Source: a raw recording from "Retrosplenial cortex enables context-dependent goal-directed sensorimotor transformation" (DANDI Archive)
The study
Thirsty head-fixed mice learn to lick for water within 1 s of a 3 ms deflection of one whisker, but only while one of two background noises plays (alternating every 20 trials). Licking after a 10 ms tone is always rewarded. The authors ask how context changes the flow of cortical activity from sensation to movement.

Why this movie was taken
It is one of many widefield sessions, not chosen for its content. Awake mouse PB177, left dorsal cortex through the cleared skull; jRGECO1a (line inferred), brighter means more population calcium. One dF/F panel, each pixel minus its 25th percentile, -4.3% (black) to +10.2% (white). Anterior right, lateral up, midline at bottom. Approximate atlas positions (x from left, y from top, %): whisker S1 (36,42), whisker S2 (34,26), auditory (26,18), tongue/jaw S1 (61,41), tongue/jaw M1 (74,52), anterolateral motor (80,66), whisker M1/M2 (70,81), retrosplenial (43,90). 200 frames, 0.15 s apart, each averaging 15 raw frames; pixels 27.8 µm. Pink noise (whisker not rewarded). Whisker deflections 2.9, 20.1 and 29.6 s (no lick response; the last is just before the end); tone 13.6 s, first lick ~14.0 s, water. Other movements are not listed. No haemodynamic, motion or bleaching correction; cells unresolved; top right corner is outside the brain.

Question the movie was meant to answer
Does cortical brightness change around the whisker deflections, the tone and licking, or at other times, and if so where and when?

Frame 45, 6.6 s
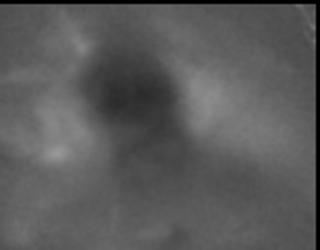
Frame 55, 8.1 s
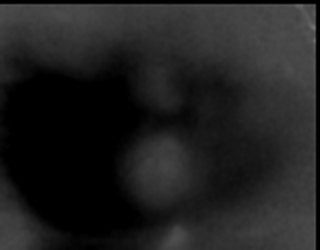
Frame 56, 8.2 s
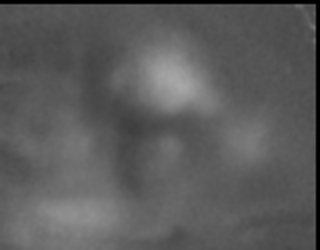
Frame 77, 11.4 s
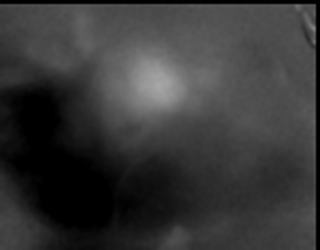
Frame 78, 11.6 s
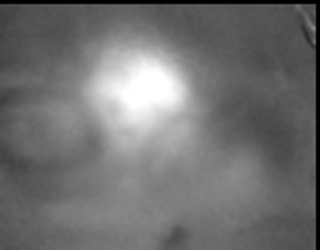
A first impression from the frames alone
One-frame, sharply bounded collapse of most posterior cortex in an awake mouse with immediate rebound. At 8.1 s a huge region falls to the display floor, then is back above baseline with a face-cortex burst in the next frame. Frontal and lateral tissue barely change, so an illumination drop is unlikely. Speed argues against blood volume (established). The pattern resembles a local off-period with rebound, usually associated with quiet or drowsy states, in a task session. The fall reaches or exceeds the lower limit of the scale, so its depth is unknown, and indicator decay alone would have to be fast.

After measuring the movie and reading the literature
Brief, widespread dimming of calcium in awake cortex
In one awake mouse, brightness dropped for about a seventh of a second over roughly two thirds of the imaged cortex and then recovered; large drops of this kind appeared in four of five calcium-indicator clips and not in one calcium-blind clip, which did show smaller ones, and their cause was not tested.

What cannot be settled comes first. Whether neurons fell silent needs spikes or LFP, and whether the mouse was quiet needs pupil or face video. Neither was available, and raw frames could not be inspected.

What is seen is one real event. At 8.1 s a one-frame trough deeper than 1.5% covers 66% of the cortex mask, a quarter of it at the display floor, and the next frame is above baseline. Noise is normal, known activity patterns explain 96% of the frame, and displacement of its neighbours explains 0.1% of the dip, against 97% for a planted shift.

The first description needs correcting. Frontal motor sites reach their clip minimum, near -3%. The sharp border is largely clipping; edges extend over more than a millimetre. The face burst was present before the dip, so it is not a pure rebound.

The event has relatives. Wide troughs deeper than 1.5% number 16 here, 13 in a second mouse, 6 in another session of this mouse, 3 in a third mouse, and 0 in a fourth calcium mouse and the tdTomato clip: 4 of 5 calcium clips, 3 of 4 mice. Only one other event matches in size and place. The control is not empty: at 1% it has 3, and at 0.5% one dip spans 80% of its mask. So calcium is favoured for the large drops, with one control clip, and a small blood or light component may ride on them.

The off-period reading is weak. The next frame is brighter than the previous one in 9 of 16 events here and 20 of 43 overall. The widest trough is unusual against surrogates (P about 0.035, uncorrected), but troughs do not significantly outdo peaks in this clip (P=0.20-0.24). Two other calcium clips do lean to troughs, yet a third leans to peaks and the tdTomato clip leans to troughs at 1%. Fewer troughs follow reward, but few also occur late in the clip.

Irregular spontaneous fluctuation is therefore the best explanation. There is no 1-3 Hz spectral peak. Averaging 15 frames sets the 0.15-s grain and could alias faster activity; percentile subtraction and the display floor shape the apparent depth and border. None would create the spatial pattern.

Speed is ordinary for this sensor (half-decay 110-180 ms). Strong patchy resting fluctuations in jRGECO1a mice are published (PMC10592480); passages read in the source paper use pre-stimulus activity only through correlations. New here is only the description of wide one-frame troughs in task clips.

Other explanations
1. Discrete local off-period with rebound, about 12%. FOR: in PB176 and PB177's second session the widest trough exceeds surrogates more than the widest peak does (trough minus peak P=0.052 and 0.004 at 1.5%); speed; patchy spread. AGAINST: in this clip that asymmetry is not significant (P=0.20-0.24 at three thresholds), PB190 leans to peaks (P=0.89), and tdTomato shows a trough bias at 1% (P=0.012), so the bias is not specific to calcium. Next frame exceeds the previous one in 9 of 16 events here, or with a stricter mask 11 of 19 here and 20 of 43 over all clips, so rebound is at chance. Spikes and LFP, the decisive test, cannot be examined.

2. Haemodynamic, movement or lighting artefact, about 8%. FOR: no correction; smaller brief dips in the one control clip. AGAINST: displacement explains 0.1%; an island and far lateral cortex are spared; the control's large changes at licking last about 2 s and follow edges, midline and vessels. The control animal and behaviour differ.

3. Corrupted raw frames in the average, about 2%: noise, shape and recurrence argue against; raw frames not inspected.

4. Evoked by an event, about 3%: nearest listed events are at 2.9 and 13.6 s; unlisted movement untested.

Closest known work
Nearest opened: PMC10592480 (Shahsavarani et al. 2023; passages). Same: awake head-fixed Thy1-jRGECO1a mice, widefield, strong patchy fluctuations in quiet rest that fall with locomotion; power at about 0.1-6 Hz higher at rest in anterior lateral frontal cortex and about 1-4 Hz in visual cortex; discusses thalamocortical resonance or slow-wave-sleep-type activity; corrects for blood. Differs: no task, most prominent in anterior lateral frontal cortex. Left as new: only the description of one-frame, wide, mostly posterior troughs in task clips, without a shown cause.
PMC6181368 (opened): sensor decay of 110-180 ms, which explains the speed.
PMC5401891 (opened): reviews slow waves as alternating silence and activity, also in resting wakefulness; own data are voltage imaging from anaesthesia toward waking.
PMC9722264 (opened): persistent versus slow-wave states with silent periods; notes similar activity in awake rest; its slow-wave data are under isoflurane.
PMC5593855 (abstract only): human EEG; summarises Vyazovskiy's rat local off-states in waking; that original was not opened.
PMC12632314 (abstract only): optogenetically induced local ON/OFF periods in awake mice, not spontaneous.

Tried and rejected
Single corrupted frame: noise, component fit and recurrence argue against it. Motion: whole-field displacement explains 0.1% of the dip, planted shift 97%; earlier motion tests failed or were insensitive and are not relied on. Frontal sparing: rejected. Stereotyped footprint: rejected; f55 correlates 0.18-0.55 with five other trough maps. Rebound as a rule: rejected, 9 of 16 here, 20 of 43 overall. Trough bias as an off-period sign: rejected for this clip and not calcium-specific. A 1-3 Hz rhythm: no spectral peak. Loss after reward: not separable from time in the clip. Complete absence in the control: rejected below 1.5%.

